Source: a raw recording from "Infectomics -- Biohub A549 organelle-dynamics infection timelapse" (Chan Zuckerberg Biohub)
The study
Live A549 human lung adenocarcinoma cells carrying fluorescent reporters are filmed in 3D on Mantis, a correlative label-free and light-sheet microscope, under three conditions: uninfected, dengue virus (MOI 5) and Zika virus (MOI 5), with 81 fields each.

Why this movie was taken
It is one of the fields of the uninfected control, well B2 (no virus or vehicle added), and was not chosen for what it shows. Left panel: fluorescence, green = CAAX-mScarlet (plasma membrane), magenta = H2B-IFP (nucleus). Right panel: label-free phase of the same field, one plane. No channel reports infection. There are 11 frames, 120 min apart, from 5 h to 25 h after the other wells were infected (taking the archive's 'hours post perturbation' as the first frame); 0.260 µm per pixel. Fluorescence is a projection that may not span the cells' whole depth, shown with gamma 0.7 and fixed contrast; the brightest parts can saturate. Bleaching, drift and focus are uncorrected. Fields of one well can overlap, so they are not independent replicates.

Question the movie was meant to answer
How do the shape, position, membrane and nuclei of uninfected A549 cells behave over these 20 h, as a reference for the infected wells?

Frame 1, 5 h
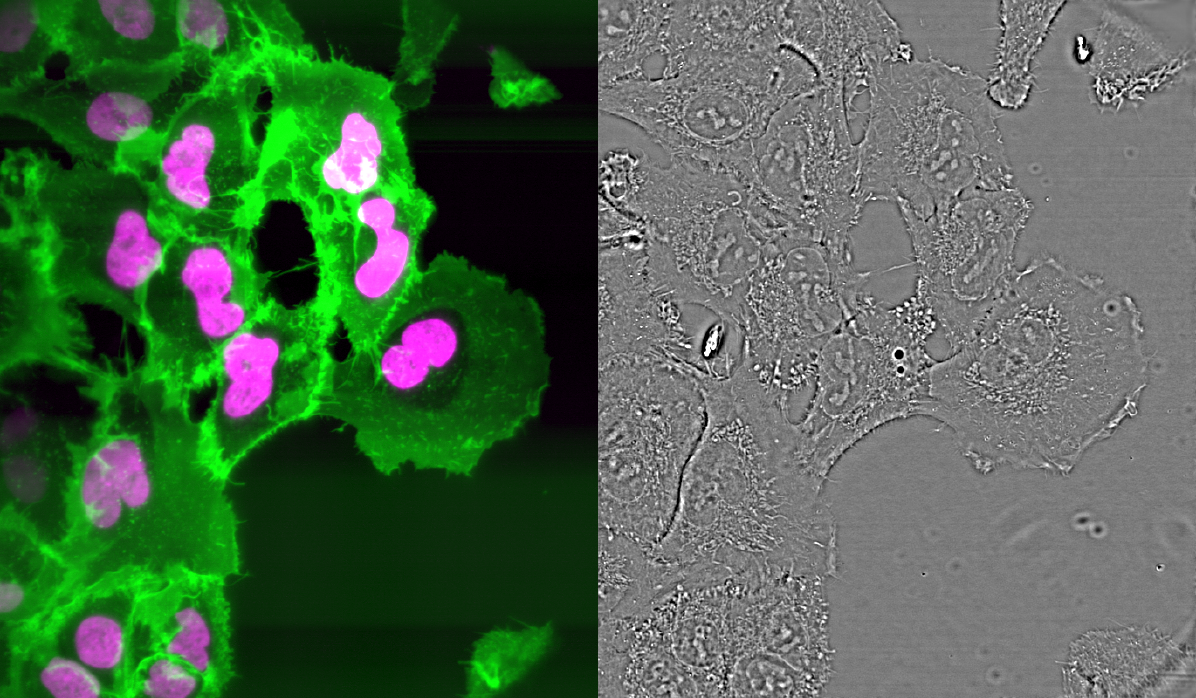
These A549 cells, a lung adenocarcinoma line with alveolar type II-like features, form an incomplete epithelial sheet bordering open substrate. CAAX-mScarlet, anchored by its lipid tail to the inner leaflet of the plasma membrane, reports protrusions, folds and cell contacts; H2B-IFP marks chromatin, so it reports nuclear shape and would reveal mitosis or apoptotic condensation. In A549 cultures generally, actin-driven lamellipodia spread cells into free space while contacts and contractility hold neighbours together, and division adds cells. With no virus added, the coming 20 h sample how far this ordinary motility, growth and turnover alone reshape cells and nuclei.

At 5 h the cells are well spread and in interphase: chromatin is uncondensed, phase shows nucleoli, and no cell is clearly rounded for division. Many nuclei are already indented or bilobed, so lobing here cannot be a sign of infection. The outermost cell spreads a broad, thin lamella with a ruffled rim into open space, yet stays attached to the sheet. Beside it, the smooth concave margin is probably under contractile tension. Membrane is densest at cell borders, where folds, overlap and filopodia stack up in projection, and fine strands reach into a gap within the sheet, either exploratory filopodia or retraction fibres.

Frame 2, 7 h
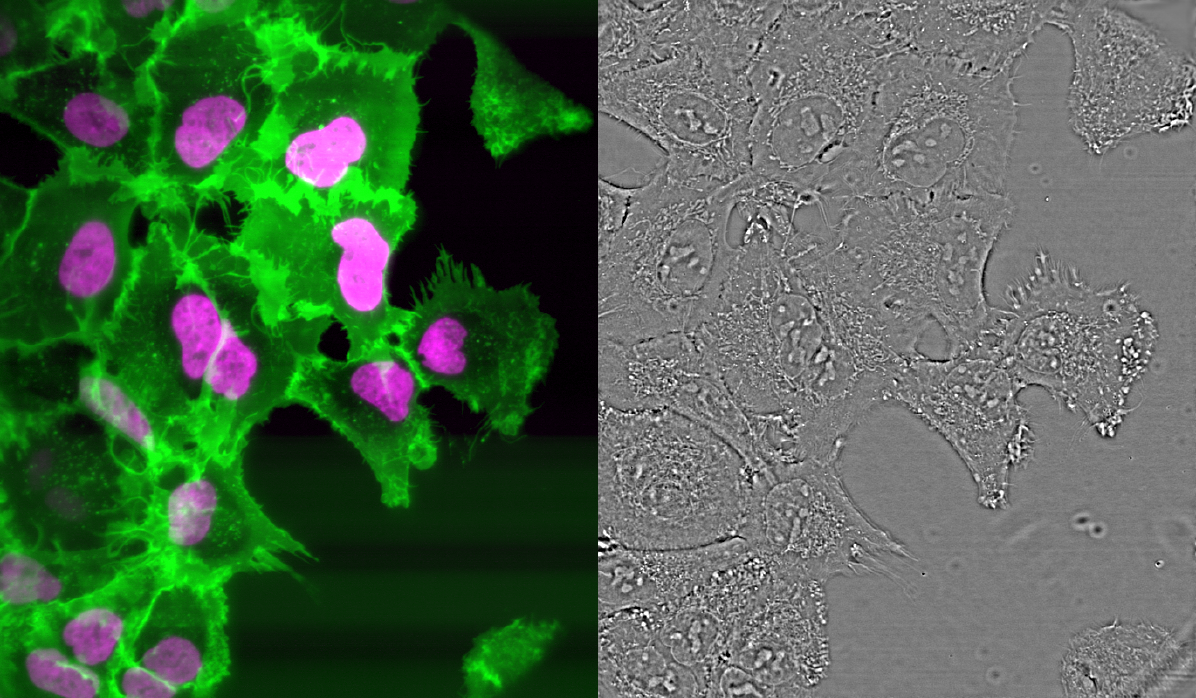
The sheet is rearranging quickly, and two of its cells have probably divided. In place of the outermost cell's broad lamella and large bilobed nucleus there are two narrower cells, whose nuclei hold about 37% and 47% of its H2B signal. Undivided neighbours kept about 75-86%, so dimming alone, which they share, would not show division. Spiky margins suggest the daughters are re-spreading along retraction fibres.

Lower in the sheet, the three-lobed nucleus has likewise given way to a smooth oval and a tapered nucleus, with about 55% and 39% of its signal. The tapered one is drawn out toward the oval, as if chromatin were still held between sisters. Both mitoses would have fallen between frames, so neighbours migrating in are not excluded.

The large gap inside the sheet has mostly closed: the neighbouring cell extends a wide lamella with a fringed edge across it, probably by actin polymerization. The smooth concave margin has become a deeper notch as cells on either side project into open space.

Several nuclei that best match earlier lobed ones are now smooth ovals, so lobing seems partly reversible. No nucleus shows mitotic or apoptotic condensation.

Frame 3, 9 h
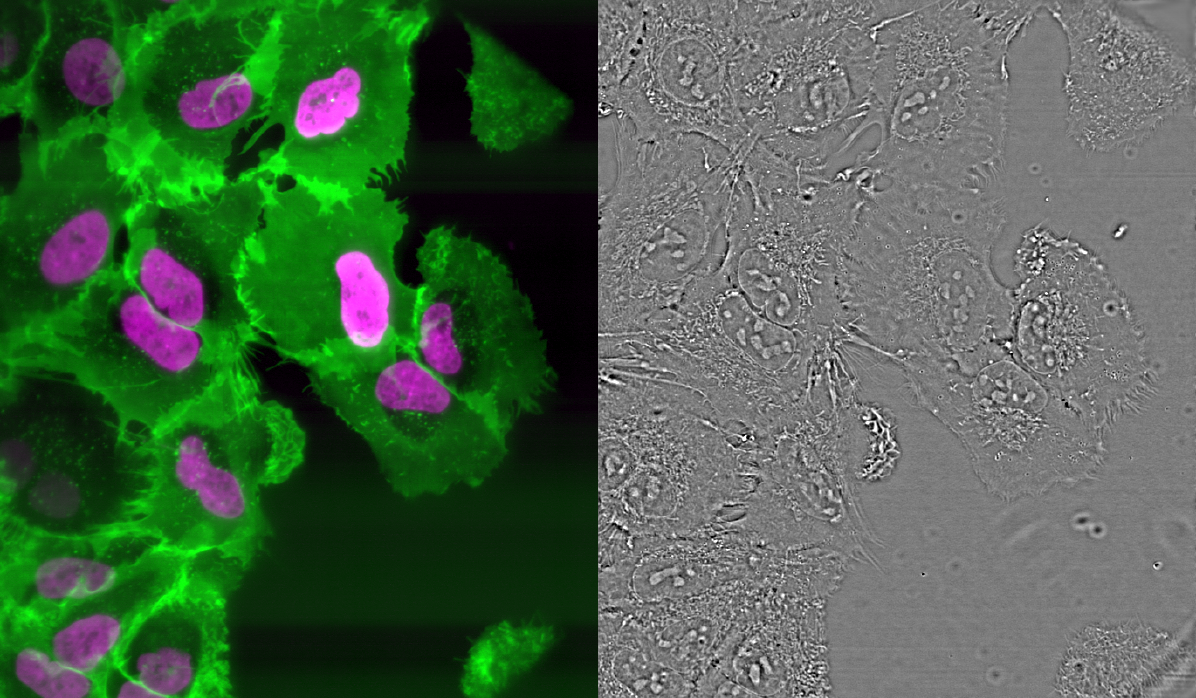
The two outermost cells, the probable sisters, have finished re-spreading and joined. They have exchanged their spiky margins for broad lamellae, filled the cleft between them and formed one straight, membrane-dense border with their nuclei close against it. This fits post-mitotic sisters but doesn't prove division, since unrelated neighbours could adhere the same way.

The other probable sisters have moved apart with chromatin still between them. The cell below the notch has a longer, constricted nucleus, and from its inner lobe a fine H2B-positive thread runs toward the tapered nucleus, which has left this field. In the overlapping field the thread spans about 50 µm to that nucleus: a chromatin bridge, probably from faulty segregation. Pull along it may help to shape the lobe, though cell movement could too. The same cell has withdrawn its pointed protrusion and raised a folded, phase-dense ruffle, probably actin-driven.

Elsewhere the sheet is pulling apart as well as sealing. The paired cells further in have shifted away from the margin, deepening the notch and leaving a fan of strands that probably includes retraction fibres. A new opening between the upper cells shows that closure is not permanent. Visible chromatin remains interphase-like.

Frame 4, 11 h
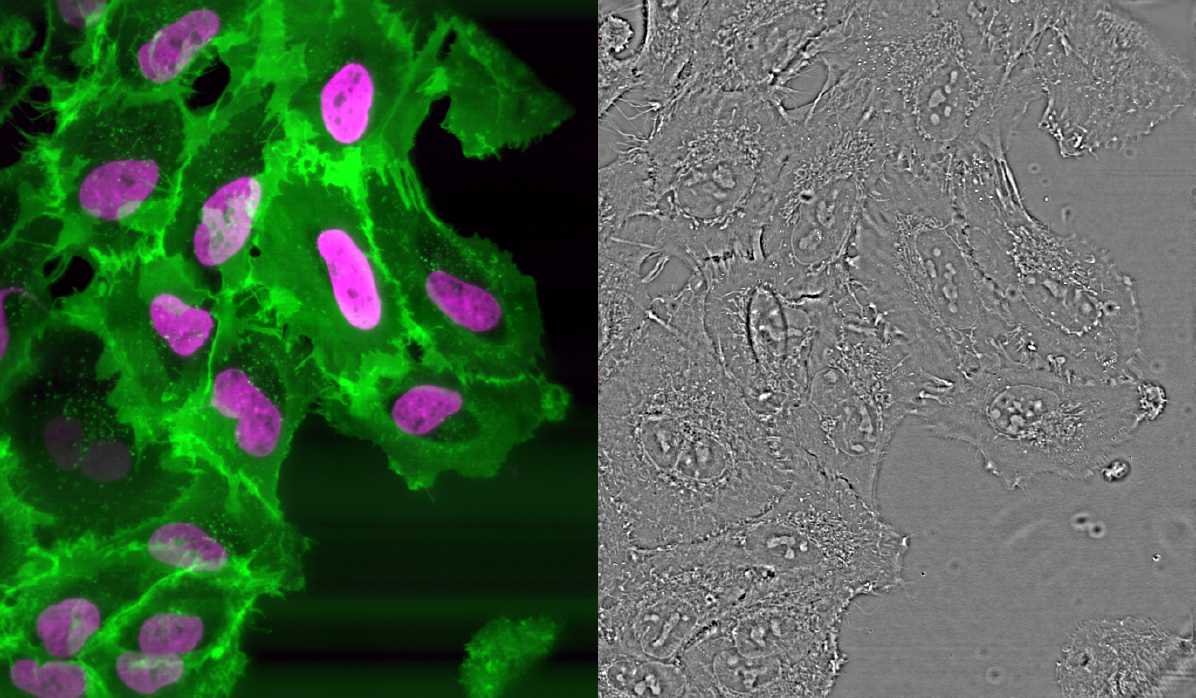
The sheet has moved outward and resealed, while two close pairs inside it have come apart. The bilobed cell below the notch has probably advanced until it meets the brightest-nucleus cell, closing most of the notch through a ragged, membrane-rich contact. The isolated cells beyond the edge have barely moved, so this is migration, not drift. The cell with the smooth upper nucleus now reaches the nearer of them, bridging a gap open at 9 h.

The advancing cell is still tied to its probable sister. Its nucleus carries an H2B-positive thread, and the sister's nucleus, back at the sheet's far inner side, has a thick curved tail. In the overlapping field the two join in one straight, taut-looking bridge about 55-60 µm long, passing over the large cell between them.

The outermost pair's straight border was short-lived: their nuclei have separated, and the upper one has stretched along its bright neighbour, joined to the cell above by parallel strands that are probably under tension. The paired cells further in also seem to have parted, so contacts remodel readily without virus.

The lobed upper nucleus is now oval, while the advancing cell's stays constricted, so lobing can persist as well as reverse. No mitotic or apoptotic chromatin is visible.

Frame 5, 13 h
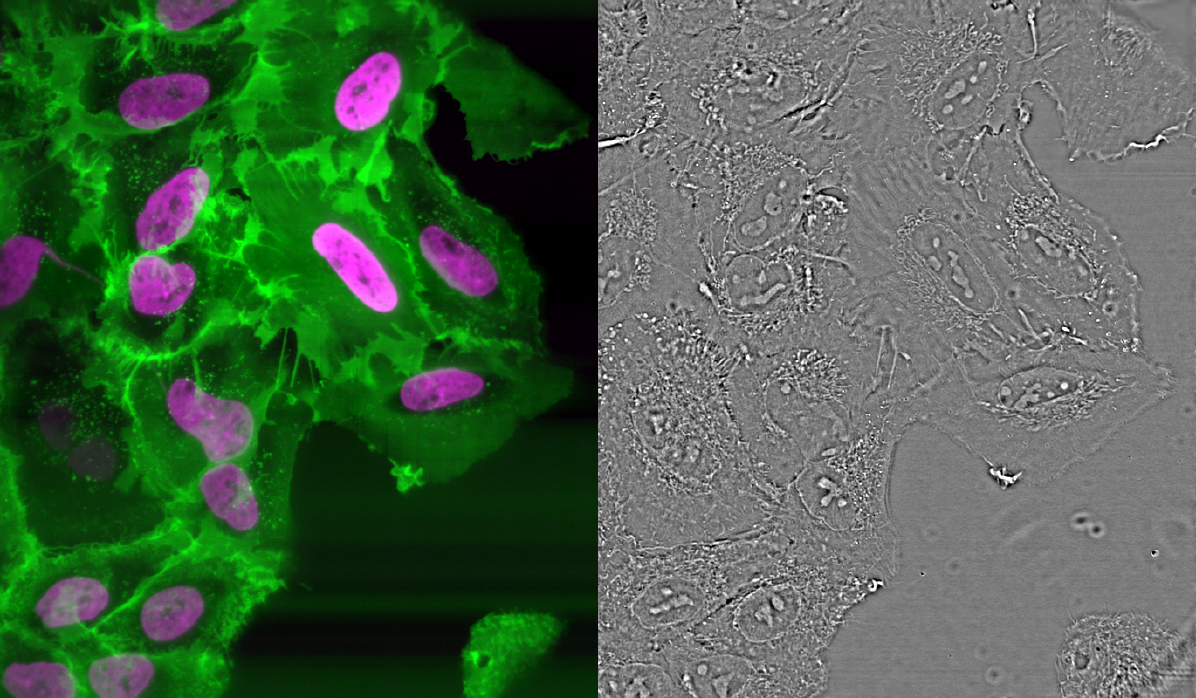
The cells inside the sheet are regrouping while the outer cells keep spreading. The upper inner cells have moved apart, and two nuclei further down now almost touch, one clearly notched, above a dense arc of membrane. The advancing cell's nucleus has shifted inward and its contact with the brightest-nucleus cell has partly opened, leaving long strands that are probably retraction fibres. A neighbour's nucleus now lies against this still-constricted nucleus, so cells are crowding here while gaps higher up have sealed.

The outer upper cell has lost the parallel strands to its neighbour above, leaving a smooth concave edge that may be under tension. The lower probable sister of the outermost pair has a broader, smoother outer lamella and a longer nucleus, consistent with cytoskeletal stretching.

The chromatin bridge now shows as two facing H2B-positive tails, a long one from the nucleus at the sheet's far inner side and a short one from the constricted nucleus. The bridged nuclei have drawn closer, to about 45 µm, and the tails bend, so the bridge has probably slackened. Its middle is not resolved here, so continuity cannot be judged at this moment. No mitotic or apoptotic chromatin is visible.

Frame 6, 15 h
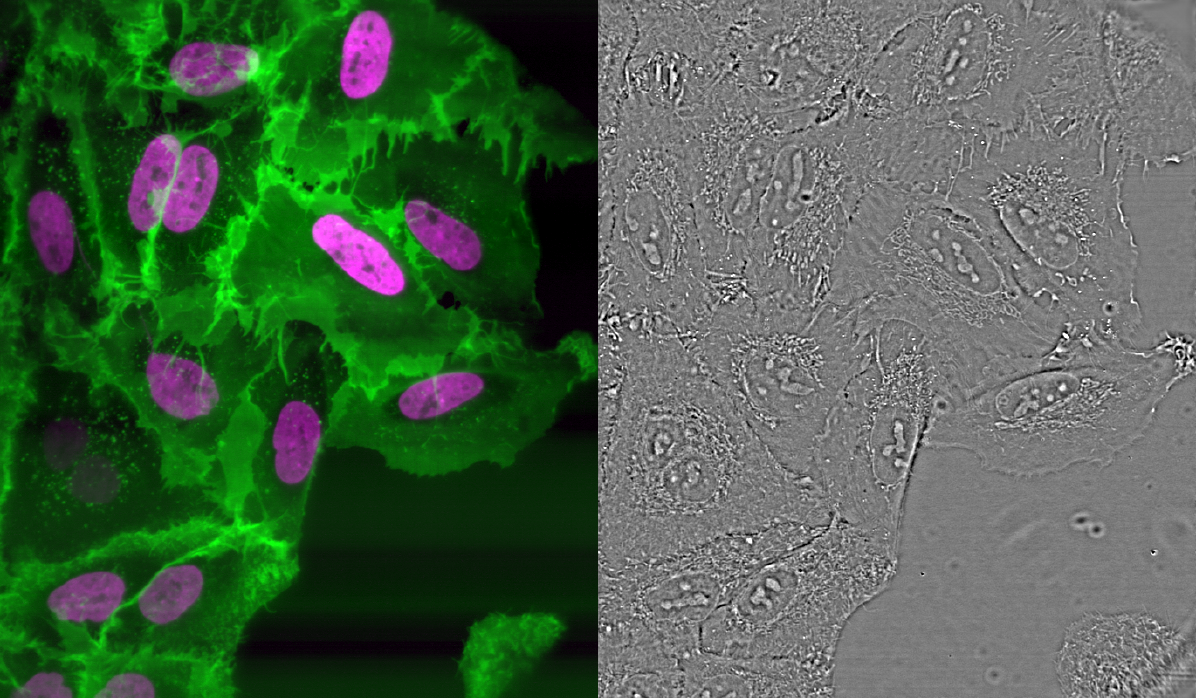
The cells are sealing the outer margin again while changing neighbours further in. The upper cell sends a broad, fringed lamella over the gap that had left the outer upper cell with a concave edge, so that edge was temporary. The lower probable sister of the outermost pair has exchanged its pointed tip for a smooth, rounded lamella, probably by retraction on one side and actin-driven spreading on others.

The two crowded cells below have separated: one has moved into the former notch, its straight, phase-dense free edge probably under tension. The other's constricted nucleus is now nearly round, suggesting reversible deformation. Likewise, the two almost-touching inner nuclei now probably lie side by side as smooth ovals, with a membrane fold between them.

The rounded nucleus is still bridged to the far inner one. A fine H2B-positive thread can now be followed from one to the other, over about 35 µm, so the bridge survived the 13 h crowding. The nucleus has rounded as the bridge shortened, which fits relief from pulling, although relief from its crowding neighbour could do the same. No mitotic or apoptotic chromatin is visible.

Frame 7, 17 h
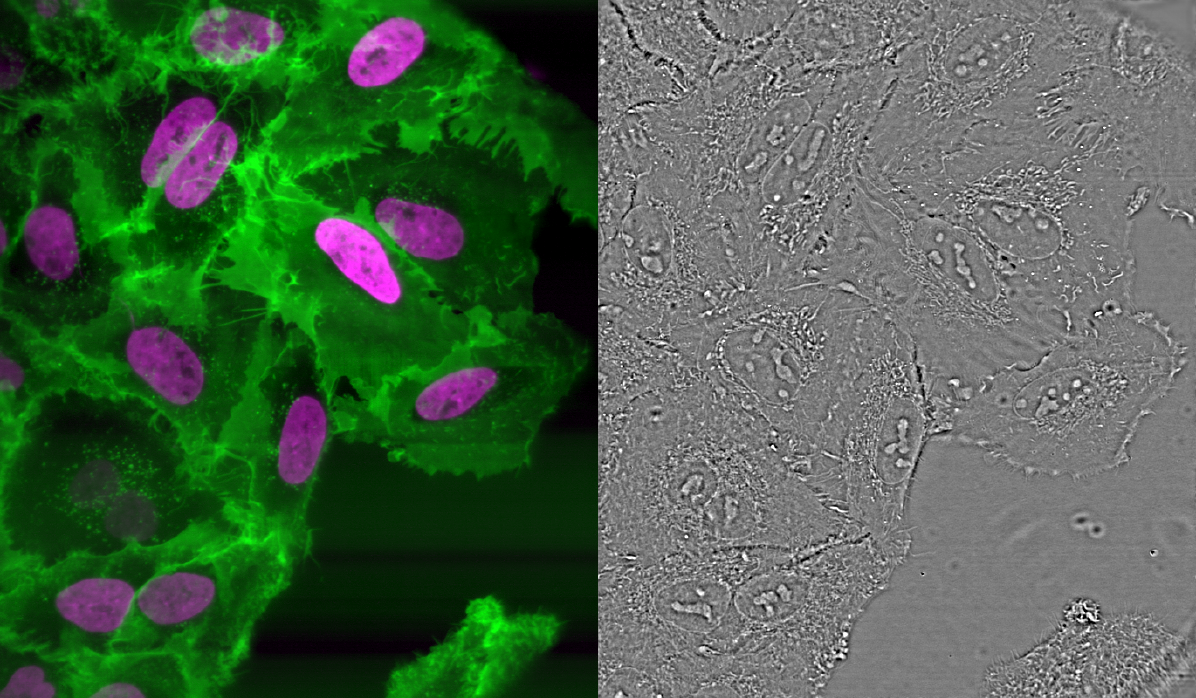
The sheet stays sealed while its cells slide over and between one another. The brightest-nucleus cell pushes a fan-shaped, fringed lamella inward toward its neighbours, the lower probable sister of the outermost pair spreads outward and closes the small holes above it, and a new small opening appears at its contact with the cell in the former notch. Beyond the margin, the isolated cell sends a protrusion with a phase-dense ruffle toward the sheet, probably active migration.

The bridged sisters have moved closer together. About 22 µm now separates the far inner nucleus from the rounded one, and an H2B-positive thread still links them, so migration shortens the bridge as readily as it lengthens it. The rounded nucleus has spread to a smooth oval without any lobe, as expected if little tension now reaches it through the thread.

The paired inner nuclei have turned together and remain side by side with membrane between them. By contrast, the large cell with two dim nuclei shows no border between them, so it is probably binucleate. No mitotic or apoptotic chromatin is visible.

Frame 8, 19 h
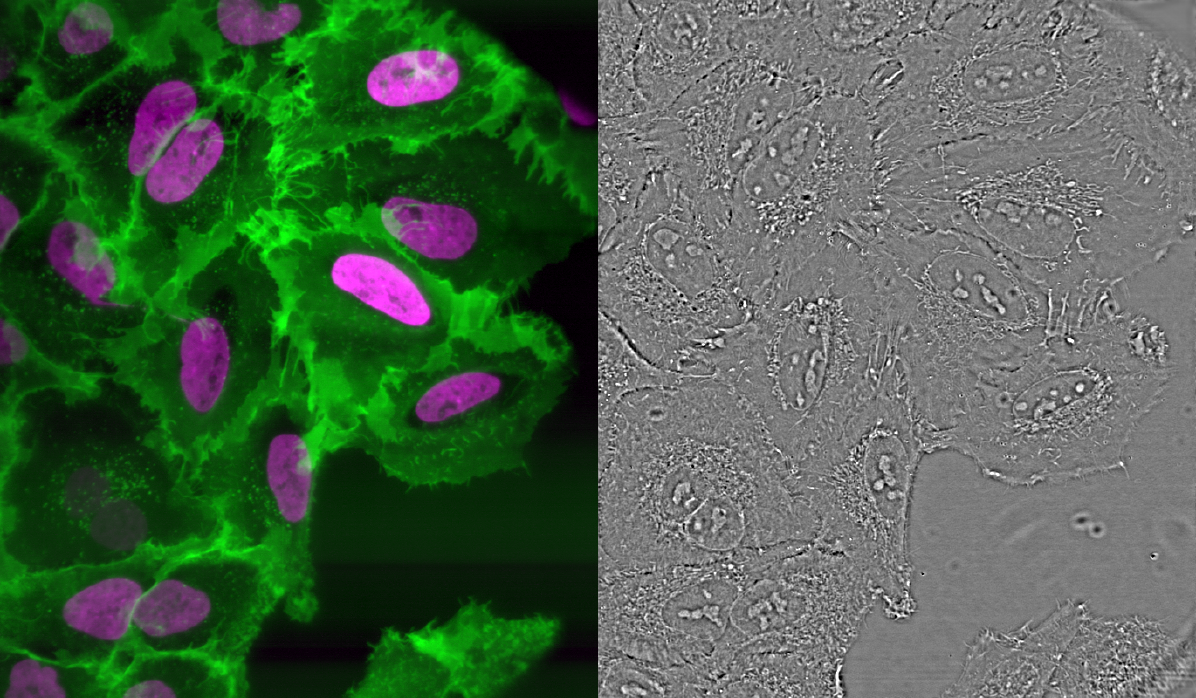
The sheet's inner cells are pushing outward, and the chromatin bridge persists as they go. The formerly rounded nucleus has moved toward the brightest-nucleus cell and become a narrow oval. From its tapered end an H2B-positive thread runs to the thicker tail of the far inner nucleus, with a bright bead partway and a thin, dim stretch beside it. That fits sisters still joined after faulty segregation. The bridge has kept its length, about 24 µm, because both nuclei moved the same way, so stretching is unlikely to explain the narrowing; crowding or the cell's own elongation is an alternative.

The brightest-nucleus cell's fan-shaped lamella no longer reaches inward; a spiky, membrane-dense border has replaced it, perhaps because protruding neighbours halted or displaced it. The cell at the former notch has slid back along the free edge, stretching a concave, probably tense margin that ends in a phase-dense ruffle, while the small hole beside it has closed.

The paired inner nuclei remain separated by membrane, although one is newly indented. No mitotic or apoptotic chromatin is visible.

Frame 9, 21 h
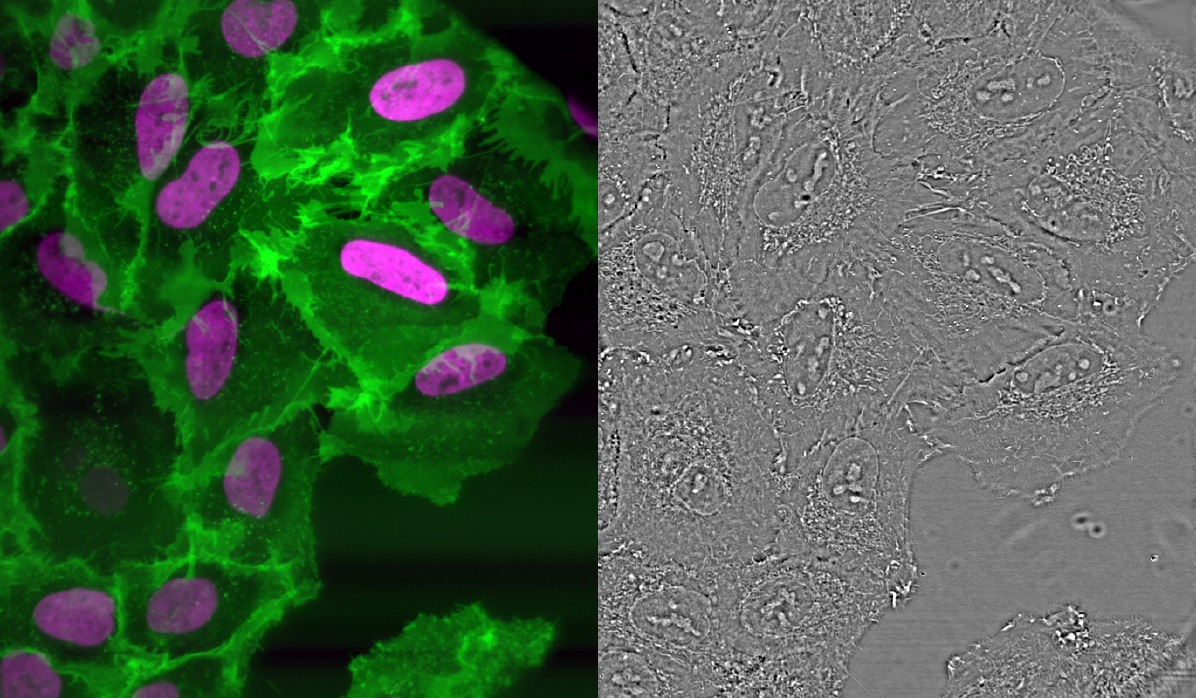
The inner cells are separating while their neighbours form new contacts. The paired inner nuclei have come apart along with the cells around them, one narrowing to a smooth oval and the other becoming kidney-shaped, so closeness and indentation need not go together. The upper cell has replaced much of its spiky inner border with a broad, smooth lamella. Its contact with the brightest-nucleus cell has partly opened into small gaps crossed by strands, probably retraction fibres or stretched adhesions.

The former-notch cell has drawn its nucleus inward and its narrow body has broadened, so the long, tense-looking shape was temporary. The lower probable sister of the outermost pair extends its lamella further over open substrate.

The chromatin bridge still links its two nuclei, about 23 µm apart, but its thread now bends sharply before reaching the formerly rounded nucleus. A bent thread is probably not under much tension, and that nucleus has widened slightly, so pulling seems weak at this moment. Both dim nuclei have shifted together, supporting binucleation. No mitotic or apoptotic chromatin is visible.

